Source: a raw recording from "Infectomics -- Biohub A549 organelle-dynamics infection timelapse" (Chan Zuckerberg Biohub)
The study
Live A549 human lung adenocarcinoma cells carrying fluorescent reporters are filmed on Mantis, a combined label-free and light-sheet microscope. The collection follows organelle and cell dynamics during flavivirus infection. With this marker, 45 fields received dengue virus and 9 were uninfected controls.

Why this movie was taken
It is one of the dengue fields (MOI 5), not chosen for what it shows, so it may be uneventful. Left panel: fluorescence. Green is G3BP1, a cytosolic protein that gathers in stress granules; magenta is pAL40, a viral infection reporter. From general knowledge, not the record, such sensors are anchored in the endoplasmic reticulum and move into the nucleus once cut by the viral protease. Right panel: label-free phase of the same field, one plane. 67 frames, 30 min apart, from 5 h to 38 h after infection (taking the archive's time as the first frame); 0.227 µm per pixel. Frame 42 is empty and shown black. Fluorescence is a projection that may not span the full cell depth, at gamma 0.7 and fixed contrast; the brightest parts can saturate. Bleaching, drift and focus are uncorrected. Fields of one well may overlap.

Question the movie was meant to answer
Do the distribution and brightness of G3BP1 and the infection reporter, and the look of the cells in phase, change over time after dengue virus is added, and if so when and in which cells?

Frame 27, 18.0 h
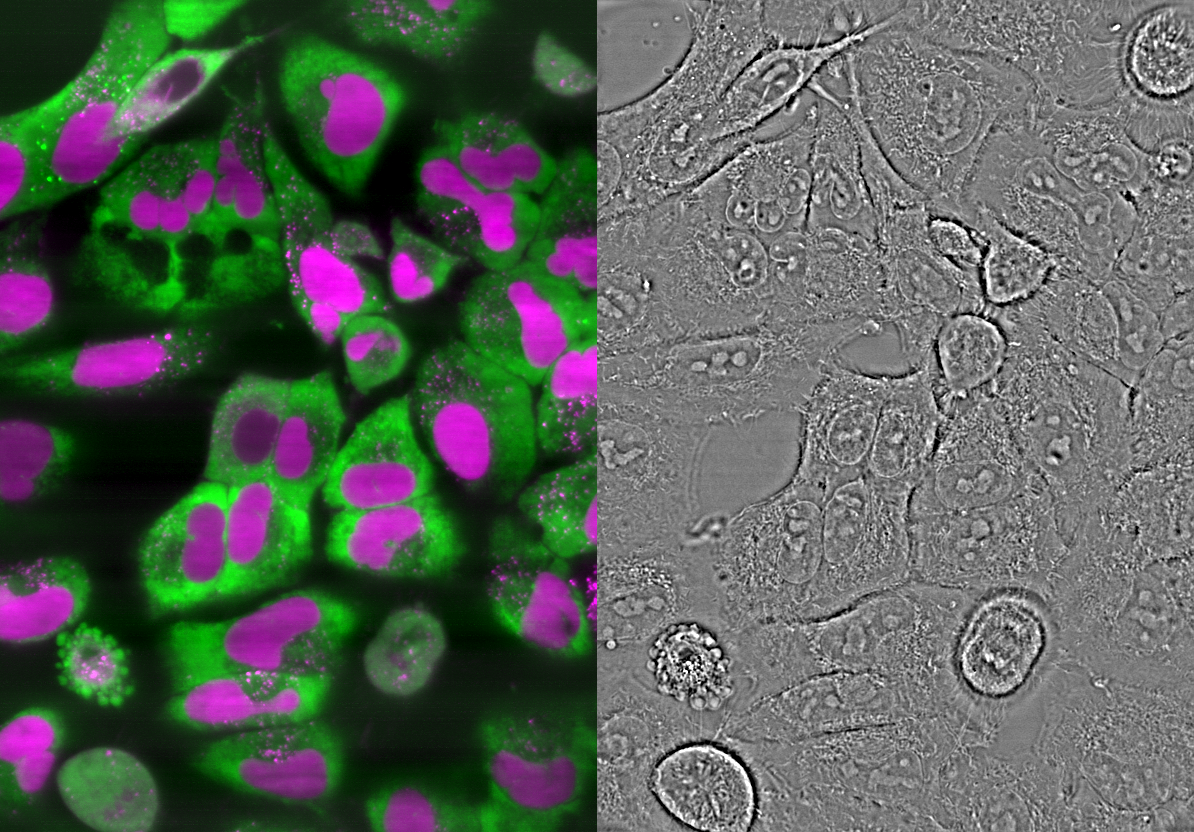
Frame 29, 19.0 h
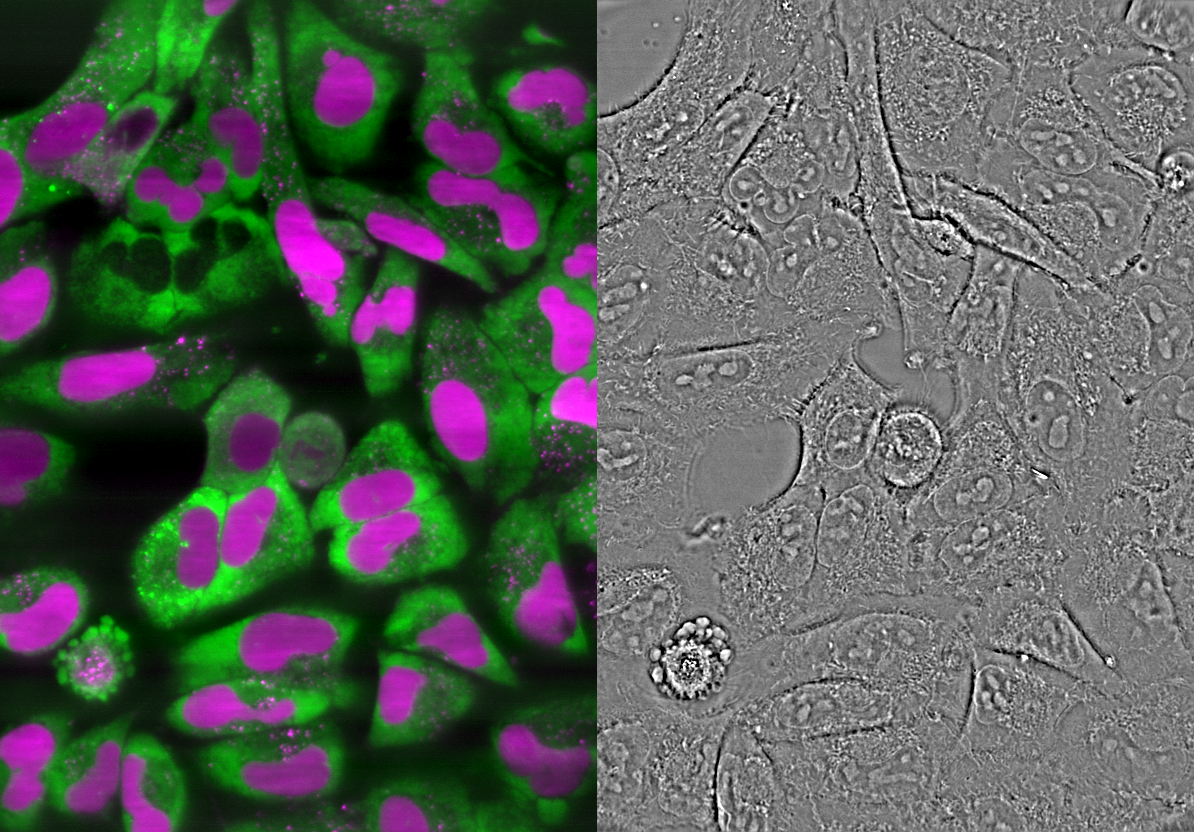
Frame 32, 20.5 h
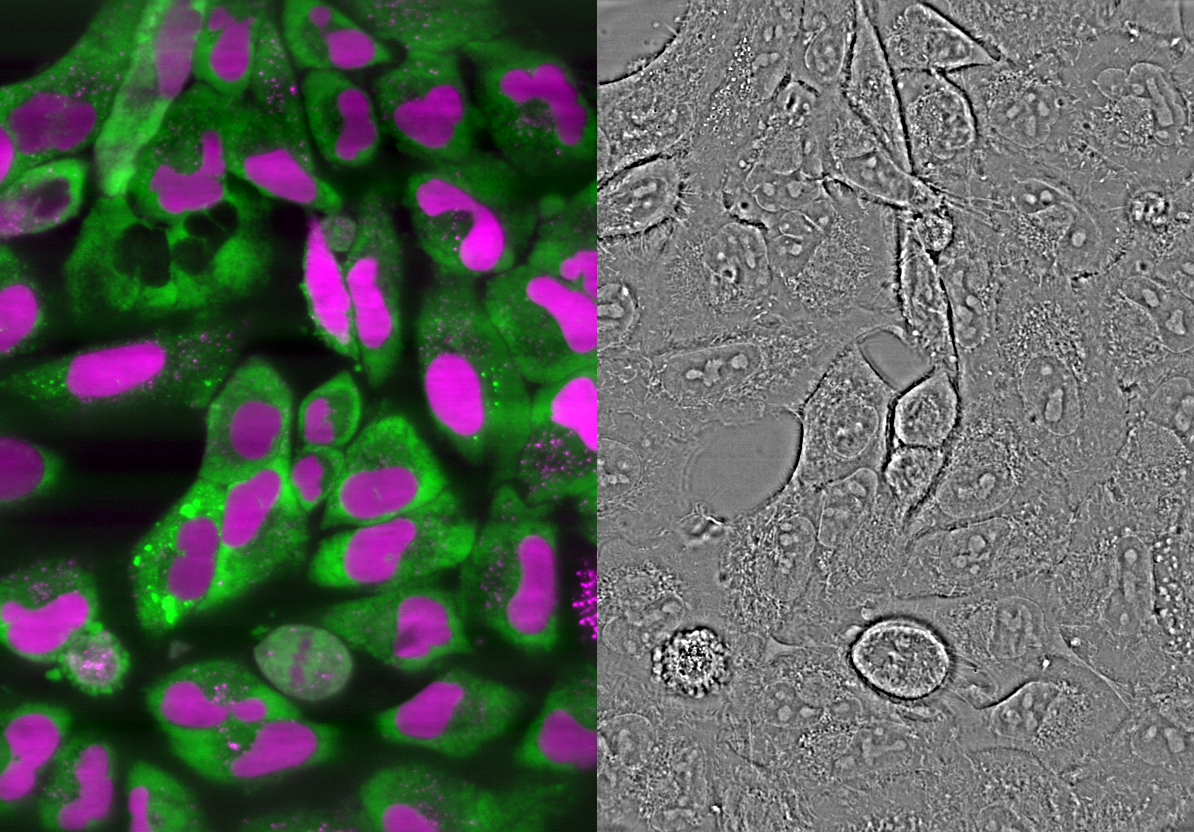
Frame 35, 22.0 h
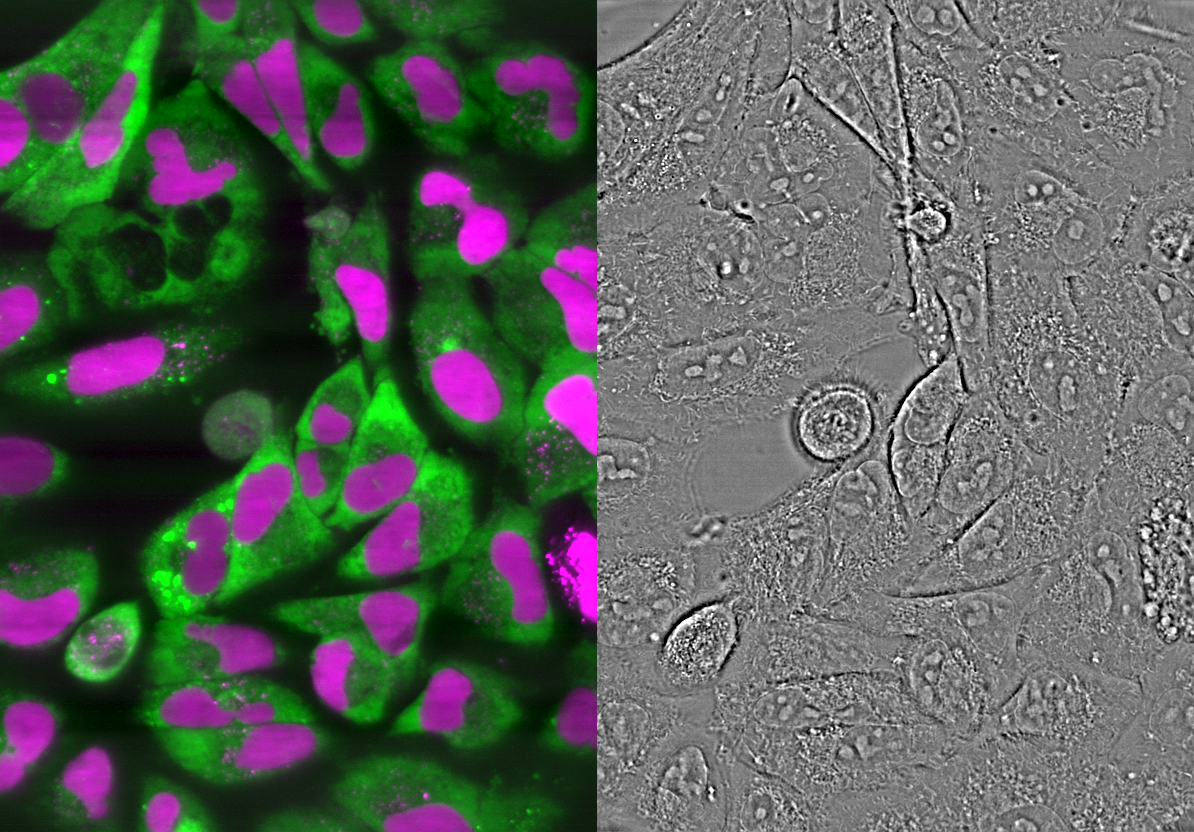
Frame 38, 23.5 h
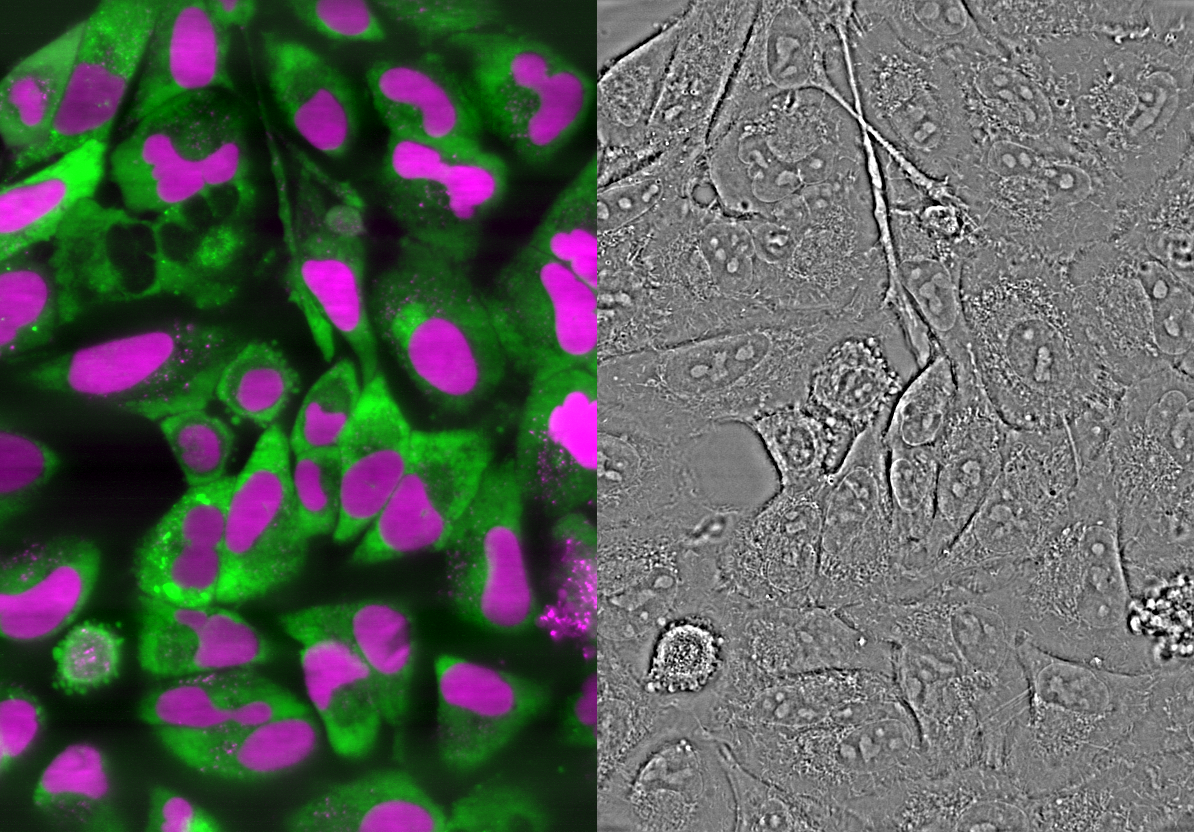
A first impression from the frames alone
An apparently nucleus-free cell fragment lasts about 20 h, holds evenly mixed pAL40 and G3BP1, then spreads. Seen: a small pale body with both signals diffuse and no visible nucleus appears next to cells that had just divided at 17-17.5 h. It stays rounded for many hours, then by 35-38 h lies as a flat, angular, spread shape. Inference: it may be cytoplasm pinched off during that mitosis, when the reporter is scattered, or shed by the spindle cell after its presumed leak at 15.5 h. With no nucleus, cleaved reporter would have nowhere to be imported, which explains the lasting mixture. Late spreading would mean the fragment still has an intact membrane and working cytoskeleton. It would be a natural test of what infected cytoplasm can do without a nucleus.

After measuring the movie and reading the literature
A nucleus-free cell piece survives and re-spreads
In one dengue-infected culture, a single small piece of cell with no visible nucleus, probably left behind when a stretched cell snapped back, stayed intact for about 22 hours with both fluorescent proteins mixed inside it and then flattened out when space opened beside it.

What could not be tested comes first: there is no z-stack, no DNA stain, no frame showing the cut, and no way to tell cut from uncut reporter. Everything below concerns one body, in one of four dengue movies.

That body is real. It is followed through all 43 recorded frames from 16.5 to 38 h. It is round, about 6-8 um across, for most of that time, spreads briefly at 24-25 h, rounds again, and from 35 h flattens to 65-99 um2 as neighbours pull away. The flat shape is the same body.

It very probably has no nucleus. G3BP1 is excluded from nuclei, and the dark hole was found in 125 of 130 measured nuclei; the fragment shows none (core/rim 0.99-1.32). Nor does it hold the bright magenta of its neighbours' nuclei. Its pAL40 is 2.4-8 times that of nucleated cytoplasm, and glare from nearby nuclei is too weak to explain this. Puncta remain, so the mixture is not perfectly even. A projection could hide a very small nucleus.

Its origin is inferred. It was separate before the neighbouring mitosis, so that suggestion fails. At 15-15.5 h a granular, puncta-rich lobe tapers into the tail of the spindle cell. At 15.5 h reporter floods the front of that cell; 30 min later the tail is gone and a compact nucleus sits in the front lobe, with the puncta-rich lobe beside it. Recoil severing this lobe fits best. Leak and re-import on nuclear rupture is known.

The idea that the piece keeps reporter because it cannot import it is only partly supported. Parent cytoplasm fell from 10.3 to 3.6 in 30 min while the lobe stayed at 9.5 or more. But the lobe also dipped, one parent spot stayed higher, and the lobe was bright before the leak, so its signal may be ER-bound. Nor can loss of reporter be claimed: integrated pAL40 fell from 482 to 177 while the body was round and returned to 382-462 when it spread, as incomplete depth in the projection would give. The pAL40/G3BP1 ratio did fall, from 0.82 to about 0.25, for reasons not settled.

No equal case was found in three other dengue movies; one has stretching mixed-colour pieces after an apoptosis-like break-up. Controls cannot test the mixture.

The biology is known in kind. Blebbisomes are nucleus-free, 5-20 um, left by a single retraction when a tube is severed, and live for 72-96 h. What remains new is one such piece carrying a dengue reporter. Nothing shows that infection caused it.

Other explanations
1. Pinched off in the mitosis at 17-17.5 h: the separate body is there at 16.5 h, while that cell is still flat with an intact nucleus. Likelihood 0.05.
2. Apoptotic body: mixed bodies that stretch do arise from break-up in A3, which weakens spreading as a sign against this; but no break-up was seen at this place and time. Likelihood 0.12.
3. Bulb on another cell's process: a phase-bright strand touches it at f43-57, but is green without raised pAL40. A thin tether is not excluded. Likelihood 0.08.
4. Small nucleated or reporter-poor cell: no G3BP1 hole, nucleoli or bright nucleus for 22 h; 125 of 130 nuclei pass the hole test. Likelihood 0.04.
5. Bleed-through, glare or projection artefact: neighbours of similar green have little magenta, and distance-matched background is low. Likelihood 0.02 for the body; but projection depth probably does shape its brightness over time.

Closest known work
Nearest, PMC11906356 (opened in passages), blebbisomes: 5-20 um nucleus-free pieces with ER, Golgi and mitochondria, left in one retraction event when a connecting nanotube is severed, blebbing for 72-96 h, from normal and cancer cells. Same: size, apparent retraction origin, no nucleus, long life. Different: the passages read do not describe infected cells or an infection reporter; continuous blebbing and organelles are not resolved here. What is left as new is only the dengue-treated setting with the reporter inside one such piece.
PMC9640912 (opened in passages): ER-anchored, NLS-tagged dengue-protease reporter; no nucleus-free fragments in the passages read.
PMC5896979 (opened in passages): NLS-GFP leaks on nuclear rupture and is re-imported on repair; fits the 15.5 h leak; no shed fragment in the passages read.
PMC12341899, PMC7500557 (abstracts only): enucleated cells still move or polarise, so spreading without a nucleus is expected.
PMC12376581 (abstract only): tumour cells shed nucleus-free fragments at capillary-like bifurcations, dependent on shear stress, unlike here.

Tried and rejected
My first draft said that pAL40 was lost or turned over, and that bleaching did not fit. Both are withdrawn: integrated signal recovers on spreading, and steady nuclei may be refilled by new cleavage, so they are no bleaching control. The draft's idea of continued protease cutting in the piece is also dropped: the rise from f23 to f26 may be compaction or dispersing puncta.
A pAL40 detector found the target (f44-67) and, among inspected candidates, otherwise mainly perinuclear zones; only the A3 pieces were real. A first G3BP1 detector returned no output (not used); a lighter one found the target (f41-55), and its inspected candidates elsewhere were lobes of nucleated cells. A pale spread shape in B2 at f57-67 was a lamella of a nucleated cell. Searches for dengue in cytoplasts gave nothing direct.

